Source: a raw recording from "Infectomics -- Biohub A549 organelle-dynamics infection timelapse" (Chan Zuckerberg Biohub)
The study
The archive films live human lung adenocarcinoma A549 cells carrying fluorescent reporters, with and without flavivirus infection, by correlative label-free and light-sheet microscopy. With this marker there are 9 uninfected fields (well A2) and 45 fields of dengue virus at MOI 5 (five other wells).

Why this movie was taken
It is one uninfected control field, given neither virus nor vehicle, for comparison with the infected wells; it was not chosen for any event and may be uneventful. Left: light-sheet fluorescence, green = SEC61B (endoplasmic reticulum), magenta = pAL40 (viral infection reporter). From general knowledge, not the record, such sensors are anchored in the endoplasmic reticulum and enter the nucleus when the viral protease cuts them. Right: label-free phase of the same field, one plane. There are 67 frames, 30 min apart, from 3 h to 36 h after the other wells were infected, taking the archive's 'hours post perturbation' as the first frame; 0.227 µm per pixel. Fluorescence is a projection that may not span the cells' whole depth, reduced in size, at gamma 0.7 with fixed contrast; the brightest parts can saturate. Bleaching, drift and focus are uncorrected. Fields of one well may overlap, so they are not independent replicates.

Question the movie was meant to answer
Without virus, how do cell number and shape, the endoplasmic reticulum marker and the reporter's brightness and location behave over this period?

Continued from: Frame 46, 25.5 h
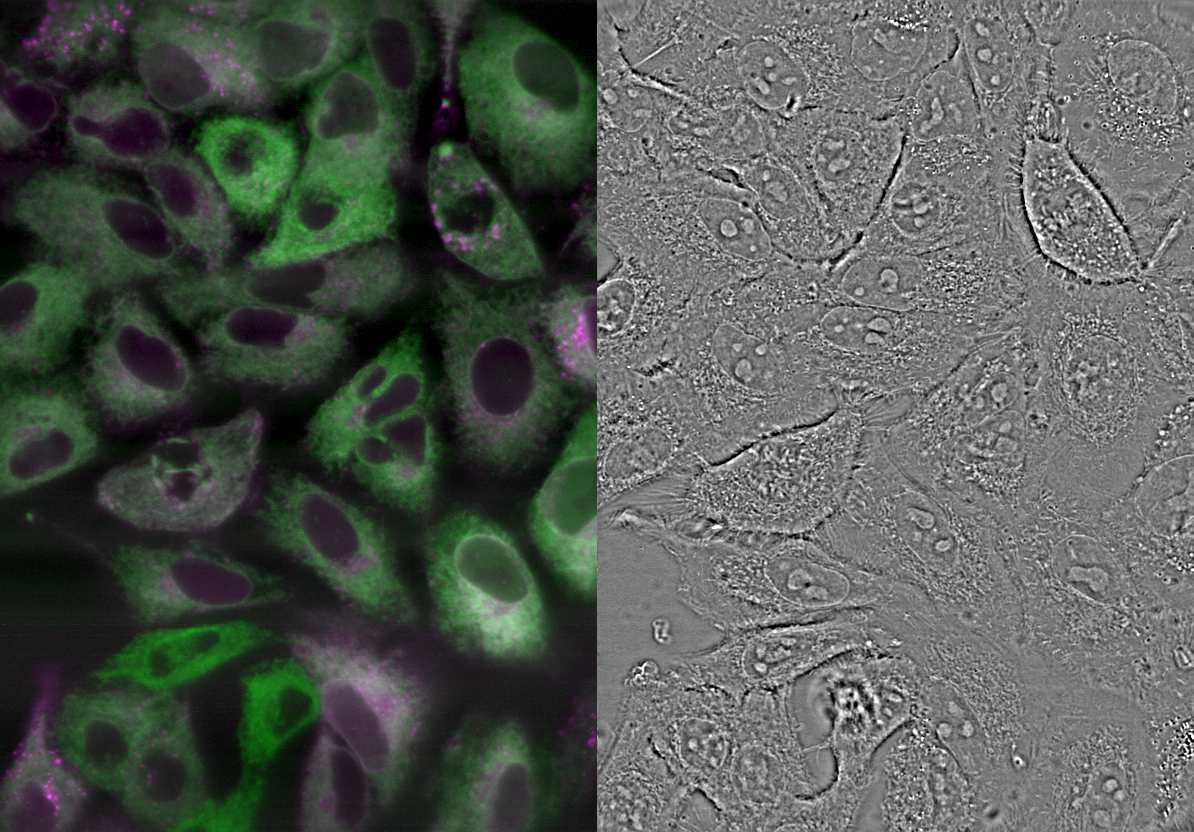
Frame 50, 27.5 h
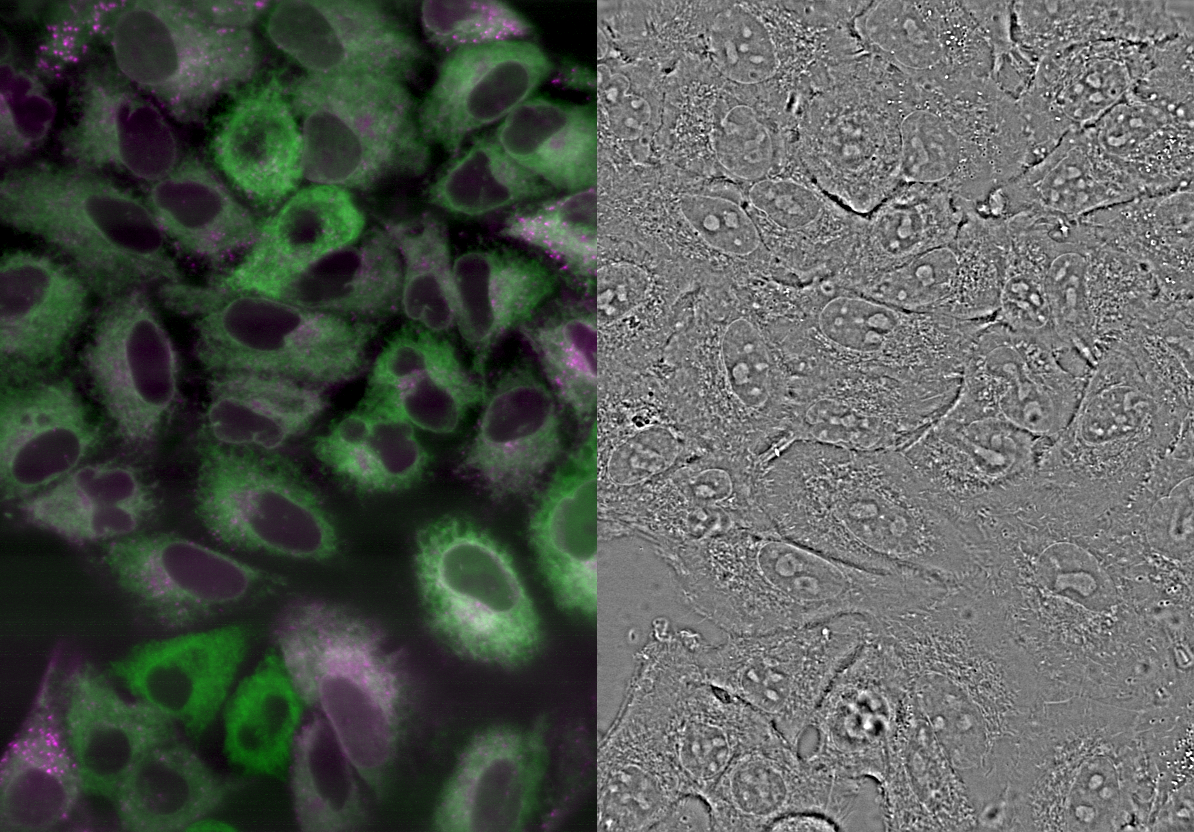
The culture divides in a cluster: four cells complete mitosis within two hours. Both cells I called probable entrants are two small cells by 26.0 h, and by 26.5 h their daughters are flattening around lobed, ER-bounded nuclei. A spread cell beside them has an intact nucleus at 25.5 h, loses that outline while still angular at 26.0 h, and is two cells by 26.5 h. The large cell at the upper edge rounds by 26.5 h, has two daughters by 27.0 h, and both are flat by 27.5 h. With many cells cycling independently, chance alone could produce this cluster.

The slow-dividing pair still has nuclei split into large and small compartments about four hours after division, whereas most new daughters have one lobed nucleus. This favours chromosome missegregation, without proving it.

Unrelated daughters now lie side by side, so adjacency alone cannot identify sisters. The reporter shows no marked nuclear shift.

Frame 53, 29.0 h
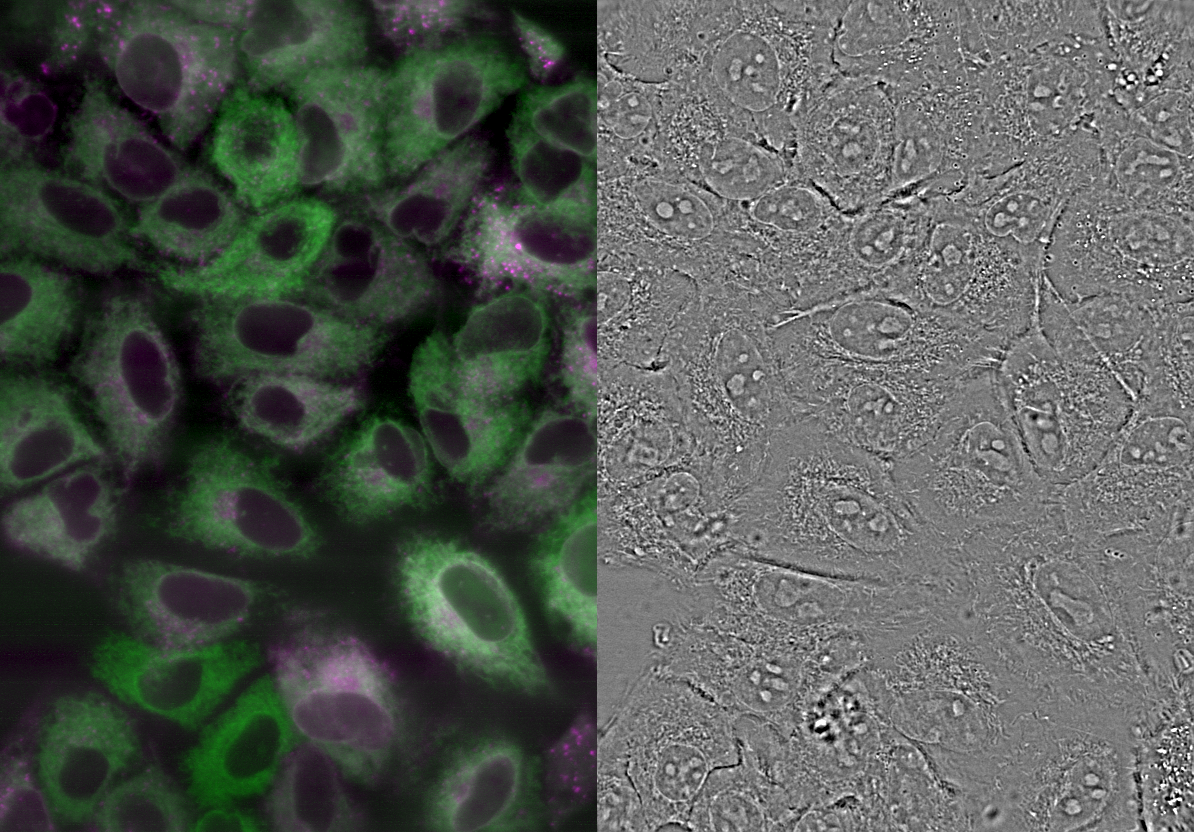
The culture turns from dividing to rebuilding nuclei and rearranging crowded cells; no new division is visible. In the slow-dividing pair, the lower daughter's small nuclear compartment is hard to separate from the main nucleus by 28.5 h, and by 29.0 h each daughter shows one oval. Lobes that rejoined would fit best, weakening my case for chromosome missegregation, although a small piece could be hidden or out of depth, especially in the upper cell, which a neighbour now overlaps. A scalloped nucleus to their left also smooths into an oval.

Crowding probably deforms other nuclei. That neighbour slides down against the upper daughter while its nucleus broadens, and another cell migrates up past the SEC61B-bright cells. Beside its former position, a nucleus gains a deep cleft by 29.0 h hours after looking nearly whole, so lobing need not follow division.

The round SEC61B-bright cell keeps visible nucleoli, arguing against mitosis. The reporter stays punctate or faintly diffuse, without a marked nuclear shift.

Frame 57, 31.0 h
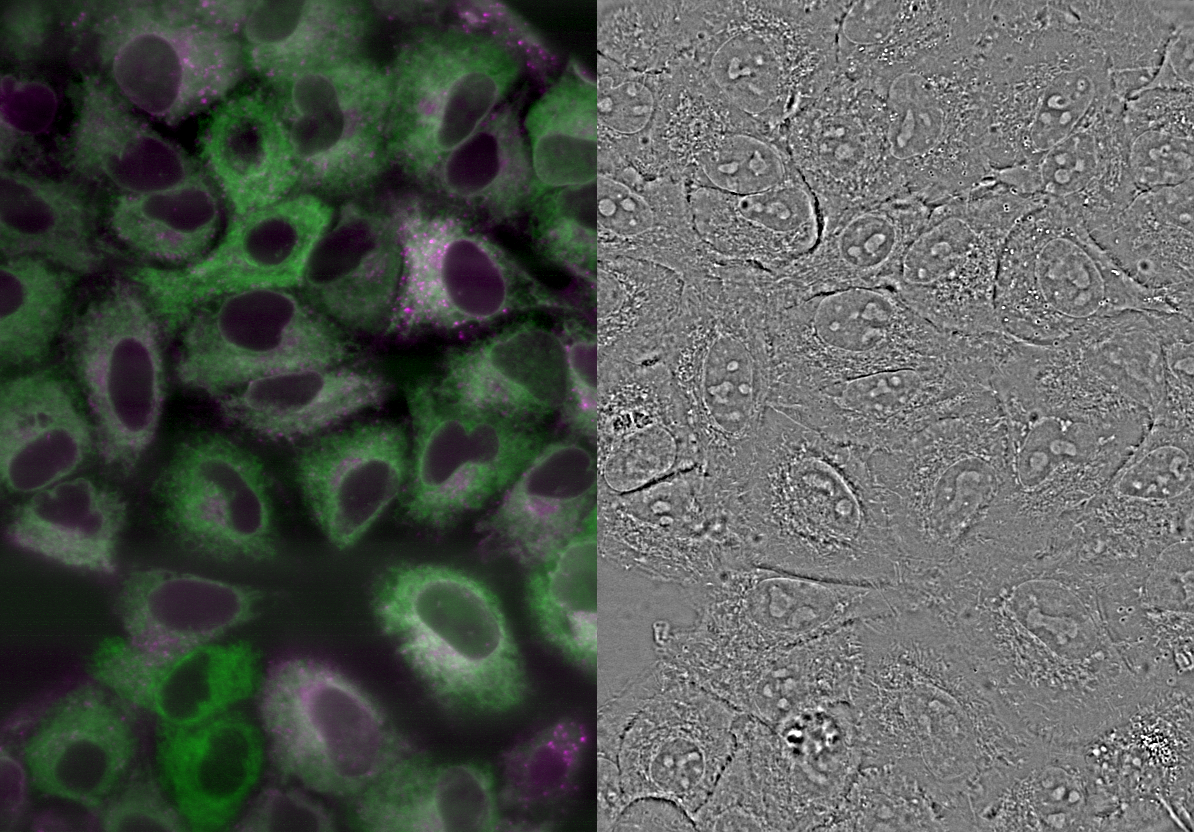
The culture spends these two hours reshaping nuclei and rearranging, with no new division visible. In the slow-dividing pair, my single ovals at 29.0 h were premature: by 29.5 h small compartments reappear beside the lower nucleus, and an ER-lined cleft splits the upper one. The upper lobes then look joined, forming one kidney-shaped nucleus around the reporter cluster by 31.0 h, while the lower becomes oval again. Changing folds and overlap within one nucleus fit better than separate missegregated fragments, though these remain possible.

The cell to their left also bends its oval nucleus into a crescent around its reporter cluster, consistent with perinuclear forces rather than division as the cause.

The puncta-rich cell migrates inward while its nucleus stays reporter-poor. A granular, reporter-rich cell near the lower edge shows diffuse central signal, as does the nucleus of a SEC61B-poor cell near the upper edge; both probably reflect uninfected background variation.

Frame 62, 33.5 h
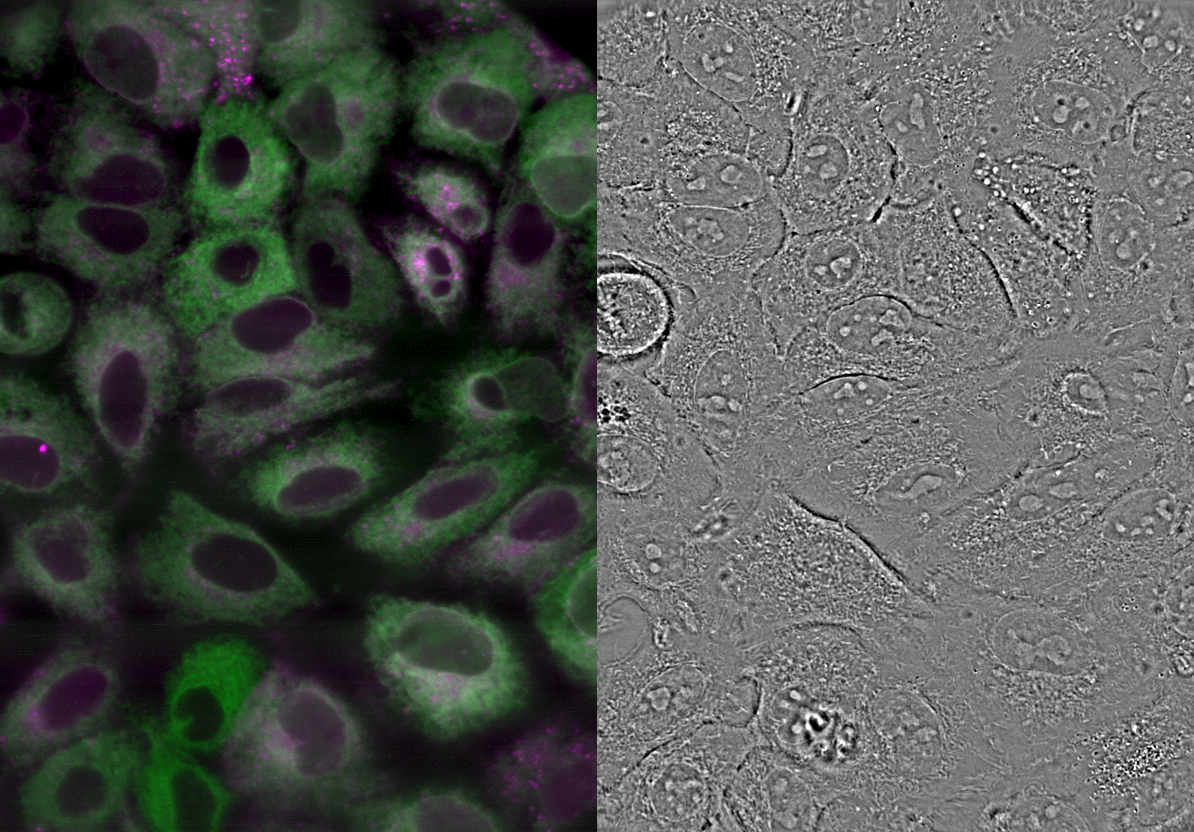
The culture is dividing again while it closes its last open spaces. The puncta-rich migrating cell still has a smooth nucleus at 32.5 h, but by 33.0 h it is spherical on retraction fibres. An irregular SEC61B gap coincides with a granular bar, probably the metaphase plate. By 33.5 h two daughters are flattening with lobed, ER-bounded nuclei and reporter puncta in both, so breakdown through early re-spreading took about an hour. At the left edge, another cell is newly round at 33.5 h, with an ER-poor central gap, and has probably entered mitosis.

Lower down, a cell migrates into the remaining open substrate and, with its neighbours, largely fills it.

The crescent nucleus opens into an oval as its cell spreads, and the notched nucleus loses its cleft by 33.5 h, again supporting reversible deformation over fragmentation.

A single reporter spot overlying one nucleus near the left edge brightens sharply at 33.0 h. A weaker spot came and went in the same part of this nucleus at about 22–27 h, so the signal may gather at a recurring site, such as an envelope fold or a focus inside the nucleus, although a vesicle above it remains possible. No nucleus shows a marked diffuse shift.

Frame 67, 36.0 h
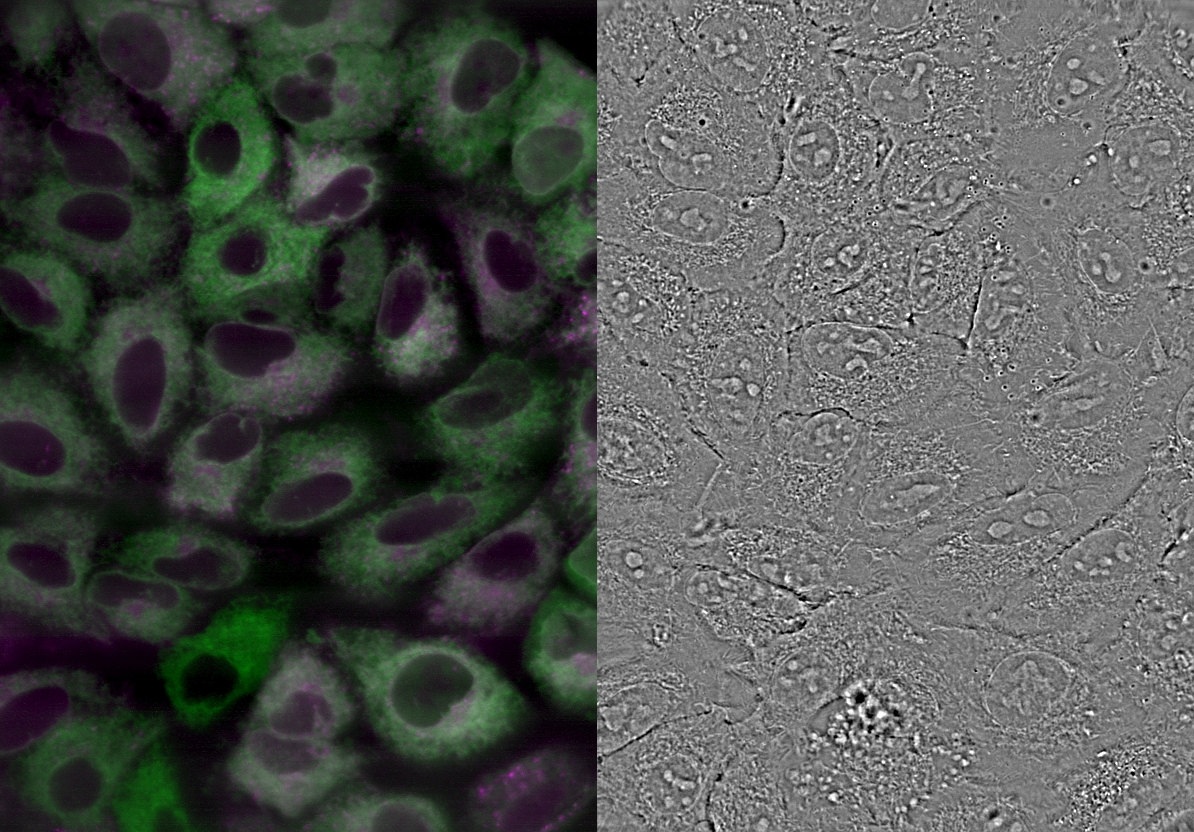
The nearly confluent culture is still proliferating. The left-edge cell was mitotic: by 34.0 h one daughter with a re-formed nucleus is visible, its sister probably out of view. Two more cells round by 34.0 h and are pairs by 34.5 h: the one whose crescent nucleus had opened into an oval, and a neighbour of the SEC61B-bright cells with a deeply notched nucleus. Earlier deformation blocked division in neither. The first cell's rounding vacates the area it had covered, which its daughters partly refill as they flatten.

Lower down, a cell with diffuse nuclear reporter is slower. Its nucleus is intact at 34.5 h; by 35.0 h ER cuts into several gaps and the reporter in them is weaker. By 35.5 h it has contracted around two separated chromosome groups, and at 36.0 h two ER-bounded lobed nuclei have regained the reporter; complete cell separation is unclear.

The puncta-rich daughters' split-looking nuclei are single by 35.0 h, though one is folded again at 36.0 h, and their bright puncta fade. The spot over one nucleus stays bright at nearly the same nuclear site until 35.5 h and is almost gone at 36.0 h, which fits a transient local focus better than a freely moving vesicle. Without virus no nucleus gains strong reporter, but bright puncta, over 200 at 3 h, are down to a handful, while the average reporter signal falls only slightly.

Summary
A549 cells adhere, migrate, divide and re-spread, building a nearly confluent layer while their ER repeatedly opens and rebuilds around chromosomes. At 3 h, islands and rounded cells leave at least a third of the substrate open; by 36 h, spread cells cover almost all of it. Some 25–30 divisions are visible or probable, several partly out of view, with quieter periods at about 5–9, 19–21 and 28–32 h. At entry, the cell contracts and ER enters the former nuclear area, as at 10 h; after division, SEC61B again outlines small, often lobed nuclei that enlarge and smooth. Breakdown to paired daughters usually takes an hour or less, but up to about 1.5 h in slower cells. Poorly attached cells recover too: the round cell I first thought unhealthy divides by 17.5 h and spreads by 19.5 h. Between divisions, cells advance lamellae and withdraw tails, closing the lens-shaped hole by 20.5 h. The small granular cell becomes debris, the only likely death.

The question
Without virus, the cells proliferate and become confluent. By eye, the field rises from about 20 to 35 cells, although migration across its borders contributes. SEC61B keeps its network and nuclear-rim pattern, varies between cells and ends roughly a quarter dimmer on average. No nucleus shows the strong reporter accumulation seen in most cells of an infected field of the same experiment by about 22 h; in a similar sensor, uninfected cells also showed no nuclear increase (PMC9640912). Weak diffuse nuclear signal occurs. Bright puncta decline steadily, from over 200 at 3 h to about 40 at 18 h and a handful at 36 h, and do so in two other uninfected fields of this well examined alongside it, while the average reporter signal falls only about 13%. Puncta-rich cells entering from the border around 25–30 h later lose theirs too. Bleaching of a slowly renewed pool, dilution by division or turnover could explain this; uniform dimming or focus alone fits poorly. The movie answers shape and location clearly, number and brightness partly, and only for one field.

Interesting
1. Interphase nuclei bend around reporter clusters and recover (19.5–24, 29–33.5 h), one nucleus turns with its cluster (19.5–21 h), and cells with indented nuclei divide. Centrosomal or actomyosin forces could deform otherwise intact nuclei; reversibility is well supported, the mechanism is not. Image centrosomes, lamin and chromatin, and perturb dynein or myosin. DNA labelling would also test whether the compartments at 25.5 h are lobes or missegregated chromosomes.

2. Weak nuclear reporter reveals when the nuclear envelope leaks. In the large cell dividing at 15.5 h it is steady until 14.5 h, falls by about 40% at 15.0 h while ER still rims the nucleus, and is back near its old level in both daughters at 16.0 h; a second cell shows a weaker version at 34.5–36 h. A soluble pool escaping through disassembling pores and then re-imported would fit, giving virus-independent background. Confidence is moderate, with only two cells and half-hour frames. Image every minute with a pore marker and a non-cleavable sensor.

3. One cell repeatedly forms and loses large vacuoles (6.5–11 h), then divides at 11.5–12 h. The vacuoles could be fused macropinosomes that do not prevent mitosis; recurrence and division are clear, identity is uncertain. Follow dextran uptake alongside endosomal and lipid-droplet markers.

